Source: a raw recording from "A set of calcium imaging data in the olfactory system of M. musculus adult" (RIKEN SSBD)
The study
Two-photon GCaMP imaging in living adult mice, at several stages of the olfactory system (sensory neuron cell bodies, their axon terminals in glomeruli, mitral/tufted cells). The collection compares activity during nasal airflow and during odors at several dilutions.

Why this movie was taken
It is one trial of an odor series, not chosen for its content. A tracheotomized mouse receives octylamine 1:100 (name and dilution inferred from the file label) for 12 s, with artificial sniffing at one cycle per 0.6 s (inferred). Onset at about 55 s is inferred from sampled trials of the series, not recorded; the end would then be near 67 s. GCaMP3 reports calcium in mitral/tufted cells, probably dendrites in glomeruli (inferred). Both panels show the same 509 x 24 µm strip, 0.66 µm per displayed pixel. Top: gray fluorescence, lightly smoothed. Bottom: dF/F against the 48-53 s mean, 4 µm blur: black no change, red +30%, yellow +80%, white +150% or more, blue -25%, cyan -50%. Frames are 0.106 s apart, each the mean of 3 scans, from 48.0 to 75.9 s of 81 s. Motion, bleaching and detector offset are uncorrected.

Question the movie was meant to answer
Does calcium in these cells change around the odor exposure, and if so where, when and in which direction?

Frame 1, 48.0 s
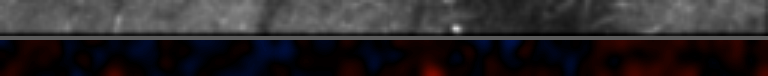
The mitral and tufted cells filmed here are the output neurons of the mouse olfactory bulb. Each typically sends an apical dendrite into one glomerulus, where axons of sensory neurons sharing one odorant receptor release glutamate onto it. Depolarization and spiking admit calcium through voltage-gated channels and NMDA receptors, and GCaMP3 reports that calcium with a lag of some hundreds of milliseconds. Local interneurons inhibit both the axon terminals and the dendrites, so an odor can raise calcium in some glomeruli and lower it in others. Because the mouse is tracheotomized, a pump probably sets nasal airflow independently of its breathing, and octylamine will test which dendrites respond.

The cells are now at pre-odor baseline, about 7 s before the inferred onset. GCaMP3 fills much of the strip as a diffuse, finely textured haze, probably interwoven dendrites, with a few thin processes and one compact bright body beside a dim stretch that may be a vessel or a gap between glomeruli. Small positive and negative departures are scattered among them, with a weak positive bias in the tissue beyond the dim stretch. Ongoing sniff-driven activity, noise or slight motion could each produce these, so one frame shows no organized response.

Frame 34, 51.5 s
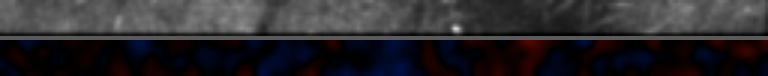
The mitral and tufted dendrites beyond the dim stretch are already pulsing weakly at the inferred sniff rate, before any odor. Averaged over that tissue, GCaMP3 signal rises and falls by about 2% every 0.6 s. The change has one sign across the region while landmarks stay put, so calcium is a likelier cause than sideways motion. The weak positive bias at 48.0 s was a peak of this rhythm, not a lasting difference between glomeruli. In other rodents airflow alone drives sensory axons in about half of glomeruli, to differing degrees (PMC13116878), so mechanosensitive or ambient-odor input is probably arriving with each sniff.

The other dendrites show little or no such rhythm, and their changes, mostly well under 30% locally, keep changing place and sign. The tissue on the near side of the bright body goes from slightly positive to slightly negative, a shift as small as the surrounding flicker. An odor response would have to be larger, and hold its place and sign over several cycles.

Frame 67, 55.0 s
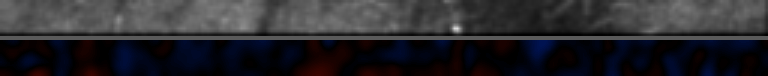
The mitral and tufted cells are still at resting calcium as the inferred odor onset arrives, apart from the weak airflow rhythm beyond the dim stretch, which continues at about 2%. The broadest rise, in the tissue well before the bright body at about 53.8 s, is gone by 54.4 s. The weak dip beyond the dim stretch at 54.4 s falls in the low half of that rhythm, though it is deeper than usual. Neither counts as glomerular excitation or inhibition. The largest local swing falls in the dim stretch, where little indicator means that even small noise gives a large fractional change. A faint rhythm there runs near 2 Hz, faster than the sniff, so it may be movement from the mouse's own breathing instead of calcium.

Stillness at this moment does not mean the cells are insensitive to octylamine. Odor must still be drawn in by an artificial sniff, open sensory neuron channels through cAMP and drive glutamate release before calcium builds up and GCaMP3 brightens. Those steps, plus the uncertain onset, could delay any response by several hundred milliseconds or more.

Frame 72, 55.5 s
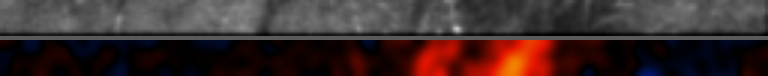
Mitral and tufted cell dendrites in one part of the strip are now being excited, the first strong, organized calcium rise of the trial. GCaMP3 signal is still flickering at 55.3 s, climbs clearly above it by 55.4 s, and reaches about 30-65% by 55.5 s. The active zone spans about 90 µm, covering tissue just before the bright body and the near half of the dim stretch, with a weaker patch between. That is about the width of one mouse glomerulus, whose median effective diameter is about 78 µm (PMC12686850), though two small neighbours are possible. Octylamine-sensitive sensory axons are probably releasing glutamate there, letting calcium into the dendrites.

The low resting signal inflates the percentage, but the dim tissue itself brightens and its landmarks stay put, so motion is unlikely. This part of the dim stretch therefore holds responsive dendrites, and my reading of it as a vessel or gap was wrong there. A narrow process about 35 µm before the zone rises by only about 5%, and other tissue on either side stays at baseline, arguing against a general arousal or airflow effect. Whether the rise lasts over several sniffs is still open.

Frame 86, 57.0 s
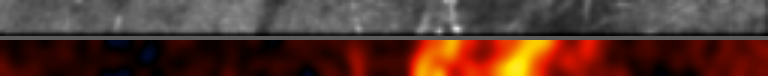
The excited dendrites now hold their calcium high, so the response has lasted about 1.5 s, more than two inferred sniffs, as an odor response should. GCaMP3 signal climbs fast until about 55.7 s, then levels off near 40-60% before the bright body and about 80% in the dim stretch. In the dim stretch it also ripples by several percent, with peaks near 55.7, 56.3 and 56.9 s, about one inferred sniff apart. Each sniff probably renews glutamate release before the calcium signal from the last one decays. The zone's edges barely move, as expected if input is confined to one glomerulus or two.

Weaker rises appear elsewhere. The far dim stretch reaches about 25% by 57.0 s, through weaker input or out-of-focus light, and the narrow process before the zone holds about 10-15%, perhaps as a dendrite of a responding cell. The outermost 75 µm of tissue, across a narrow dark cleft, steps up by about 8% near 56.1 s and settles near 5%. Tissue beyond the dim stretch leaves baseline at about 56.5 s and reaches 8-9%. These could be weakly recruited glomeruli, though a slight focus change near 56 s may add to the step across the cleft.

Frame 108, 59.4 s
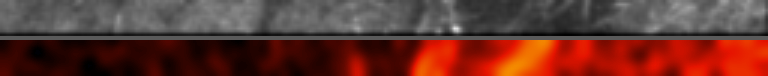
A second population of mitral and tufted dendrites is now being strongly recruited, in the tissue beyond the dim stretch, about 3 s after the first. Its GCaMP3 signal stays near 6-10% until about 58.0 s, climbs slowly from 58.2 s, then faster after 58.9 s to about 20-35% along some 110 µm, reaching the strip's end. This tissue rests bright, so low baseline does not inflate the rise, and steady landmarks with little change on the opposite side argue against focus drift. Probably another glomerulus is responding, through less sensitive receptors, slow odor build-up, delayed local excitation or release from inhibition. Cell type could matter too: during long odors in other mice most tufted cells peaked within 3 s and adapted, while many mitral cells rose later (PMC4219419).

Meanwhile the first dendrites stay excited but weaken: the dim-stretch peak falls from about 80% to 50-55%, and the zone before the bright body eases to about 35-40%. Sensory adaptation or interneuron inhibition of transmitter release could cause this. The fall is broken by pulses about 0.6 s apart, so sniffs still drive these dendrites.

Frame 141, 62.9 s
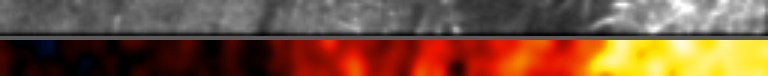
The late-recruited dendrites beyond the dim stretch become the strongest responders on the strip. Their GCaMP3 signal climbs fastest between about 59.9 and 61.2 s, from roughly 45% to 80-90%, then levels off near 100-130% in much of the zone by about 62.2-62.9 s. Fine processes stand out without moving, and the near edge of the zone is sharp, as expected if input is confined to one glomerulus. A gradual rise over many inferred sniffs suggests building receptor drive or waning inhibition; GCaMP3 kinetics alone are too fast to explain it.

A third population is now joining: from about 61 s, tissue between the dark cleft and the first zone rises, reaching about 15-30% by 62.9 s. The rise stops near the cleft, perhaps a glomerular boundary or vessel. The narrow raised process lies inside this tissue, so it may be an early responder of this group instead of the first. The first dendrites ease only slightly and still pulse by 3-5% with each inferred sniff. Tissue across the cleft stays within about 5% of baseline.

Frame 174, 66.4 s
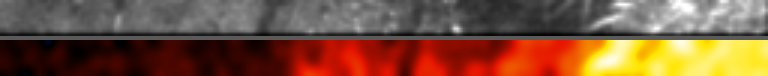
The mitral and tufted dendrites have settled into a sustained response, with at least three regions holding different calcium levels while the odor is probably still present. The late-recruited dendrites stay near 100-130% across much of their zone for about six inferred sniffs, so their excitation and inhibition have probably come into balance. GCaMP3 saturation could flatten the signal too, though its known range is larger.

The third population gains slightly by about 63.5-64.0 s, then holds near 20-35%. It now pulses by about 2.5% at the inferred sniff rate, which it did not clearly do before the odor, so each sniff is probably bringing odor to its sensory neurons. Its strong rise begins about 15 µm from the dark cleft, with only a weak fringe between. Beyond the cleft, calcium stays near baseline.

The first dendrites ease unevenly, to roughly 20-35% in patches that still pulse by 2-3%. Because the late group does not weaken, falling odor or bleaching is an unlikely cause. Adaptation or inhibition local to that glomerulus fits better.

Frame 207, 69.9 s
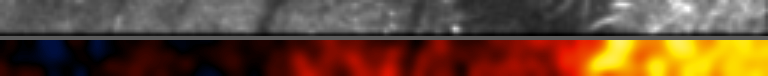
The excited mitral and tufted dendrites begin to lose calcium in all three populations, starting close to the inferred odor end near 67 s. The first and third groups hold until about 66.9 s, then fade to roughly 10-20% by 68.7 s. The late-recruited dendrites hold until about 67.4 s, then slip unevenly to about 60-90%, with some processes staying higher than the tissue between them.

A decline shared by groups that had followed different courses fits waning sensory input better than local adaptation alone. Yet the late group remains strongly active some 3 s after the inferred end, longer than GCaMP3 decay alone should allow. Both it and the third group still pulse by 2-3% at the inferred sniff rate, the third about 0.2 s later in each cycle. Because the third group had little rhythm before the odor, its pulses suggest that sniffs still carry odor left in mucus or tubing, though sensitized dendrites could be following plain airflow. Continuing excitation within the glomerulus could also sustain the late group, and the end time is uncertain.

The outermost tissue across the cleft drifts back to patchy values around baseline, with no clear inhibition, while tissue nearer the cleft stays about 3-5% above it.

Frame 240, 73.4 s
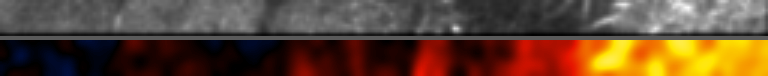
The late-recruited mitral and tufted dendrites remain strongly active about 6 s after the inferred odor end, while the third population nearly returns to rest. The late group's GCaMP3 signal holds near 55-90%, easing slowly and mainly toward the strip's end from about 72.2 s. Indicator decay cannot explain this; lingering octylamine at sensitive receptors, or self-sustaining excitation within the glomerulus, probably can.

The third group falls from about 12% to 7% on average, with the narrow process still slightly raised. It keeps pulsing by about 2.4% at the inferred sniff rate even as its mean drops, so its input still arrives sniff by sniff. The first group does not simply decay: a band about 20 µm wide just before the bright body recovers from about 12% to nearly 20% on average, 25-30% at its brightest, by 71.0 s and mostly holds. The dim stretch recovers less, from about 20% to 25%. Renewed input or rebound from inhibition could cause this, though low resting signal inflates it.

Around 71.0 s tissue across the cleft also rises weakly while landmarks alter, so that transient is probably motion or focus. A broad patch there, starting about 45 µm past the cleft, otherwise stays near 5% above rest, too weak to call a response.

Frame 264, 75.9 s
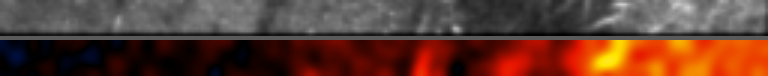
The late-recruited mitral and tufted dendrites lose calcium faster again, so the slow easing before was only a pause. GCaMP3 signal across most of the group slips from about 55-80% to 40-57%, with clearer drops by 73.8 s and again near 75.5 s. The oblique processes at its near edge fall too, but proportionally less, and their brightest parts still hold about 80%. Because those processes stay in place, motion is an unlikely cause of the difference. Individual cells sharing a glomerulus may differ in excitability or inhibition, or the processes may be less diluted by inactive tissue.

The band before the bright body holds near 20% on average and 25-30% at its brightest, and patches in the dim stretch flicker around 20-30%, both inflated by low resting signal. The third population lingers near 6%, still weakly sniff-locked. Across the cleft, one patch stays near 5% above rest and the outermost tissue lies near baseline.

Octylamine therefore probably evoked regional excitation with different onsets and decays, and no convincing inhibition. About 9 s after the inferred odor end, recovery is incomplete; lingering odor or persistent glomerular excitation both remain possible.

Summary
Mitral and tufted cells carry the olfactory bulb's output. Sensory axons release glutamate onto their glomerular dendrites, interneurons restrain both, and GCaMP3 reports the resulting calcium with some lag. From 48.0 to about 55.3 s most dendrites showed only small, shifting fluctuations, but those beyond the dim stretch already pulsed by about 2% every 0.6 s, probably driven by airflow. At 55.4-55.5 s a first population, around the bright body and in the near half of the dim stretch, rose abruptly to about 30-65%. It peaked at 40-80%, weakened from about 57.5 s, and pulsed by 3-5% with the inferred sniff. A second population beyond the dim stretch rose weakly from about 56.5 s, climbed steeply after 58.2 s and held near 100-130% in much of its zone from about 62.5 s until about 67.4 s. A third, between the first and a narrow dark cleft, rose from about 61 s to 20-35%. All three declined from about 67-68 s, near the inferred odor end. The third was near 7% by 73.4 s, but the second still held about 40-57% at 75.9 s, with some processes near 80%. These populations are probably separate glomeruli with different receptor input and inhibition.

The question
Yes: calcium changes, and it rises. The movie answers where, when and in which direction clearly for this trial, but ties the change to octylamine only partly. Apart from the weak airflow rhythm, dendrites are at rest at 48.0-55.0 s. The first region responds at 55.5 s, the region beyond the dim stretch joins weakly by 57.0 s and strongly by 59.4 s, and the third is clear by 62.9 s. Decline is under way at 69.9 s and unfinished at 75.9 s. Tissue across the cleft changes by only about 3-8%, arguing against a strong general effect. No convincing decrease appears, though weak inhibition could be hidden by drift. Three sister trials with the same odor repeat the regions, their order and the slow recovery, so these are not chance events. Odor timing is inferred, and without a trial of air alone odor specificity is not proved.

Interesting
1. The late-recruited dendrites stay active about 9 s after the inferred odor end. Lingering octylamine or persistent glomerular excitation could sustain them. The third group, which had little sniff rhythm before the odor, still pulses with each inferred sniff afterward, which favours lingering odor there. I am confident of the persistence, unsure of the cause. Recording odor concentration with a photoionization detector and imaging sensory axon terminals in the same glomerulus would separate these.

2. One population starts fast and weakens while another ramps over about 4 s. Receptor sensitivity and adaptation, changing interneuron inhibition, or different shares of tufted and mitral dendrites could set these courses; in other mice tufted cells mostly peak within 3 s of a long odor and many mitral cells later (PMC4219419). In the four trials the second group passes 10% about 1.8, 2.8, 3.3 and 3.7 s after the first, in order of file number. If that is recording order, repeated odor may be adapting its input. The difference is clear; the mechanism is a guess. A dilution series should shorten the ramp if sensitivity sets it, longer rests between trials would test adaptation, and GABA receptor blockers would test inhibition.

3. The glomerular regions follow the sniff differently. The late region pulses before odor, as airflow-sensitive glomeruli do in other work (PMC13116878), whereas the first and third pulse strongly only once odor has come. During odor the first peaks about 0.14 s before the late one in each cycle; after it the third peaks about 0.17 s behind. I am confident of the rhythm and its recurrence in sister trials, less that mechanosensitive sensory neurons cause it. Changing or stopping the pump with clean air, and recording its phase, would test this.

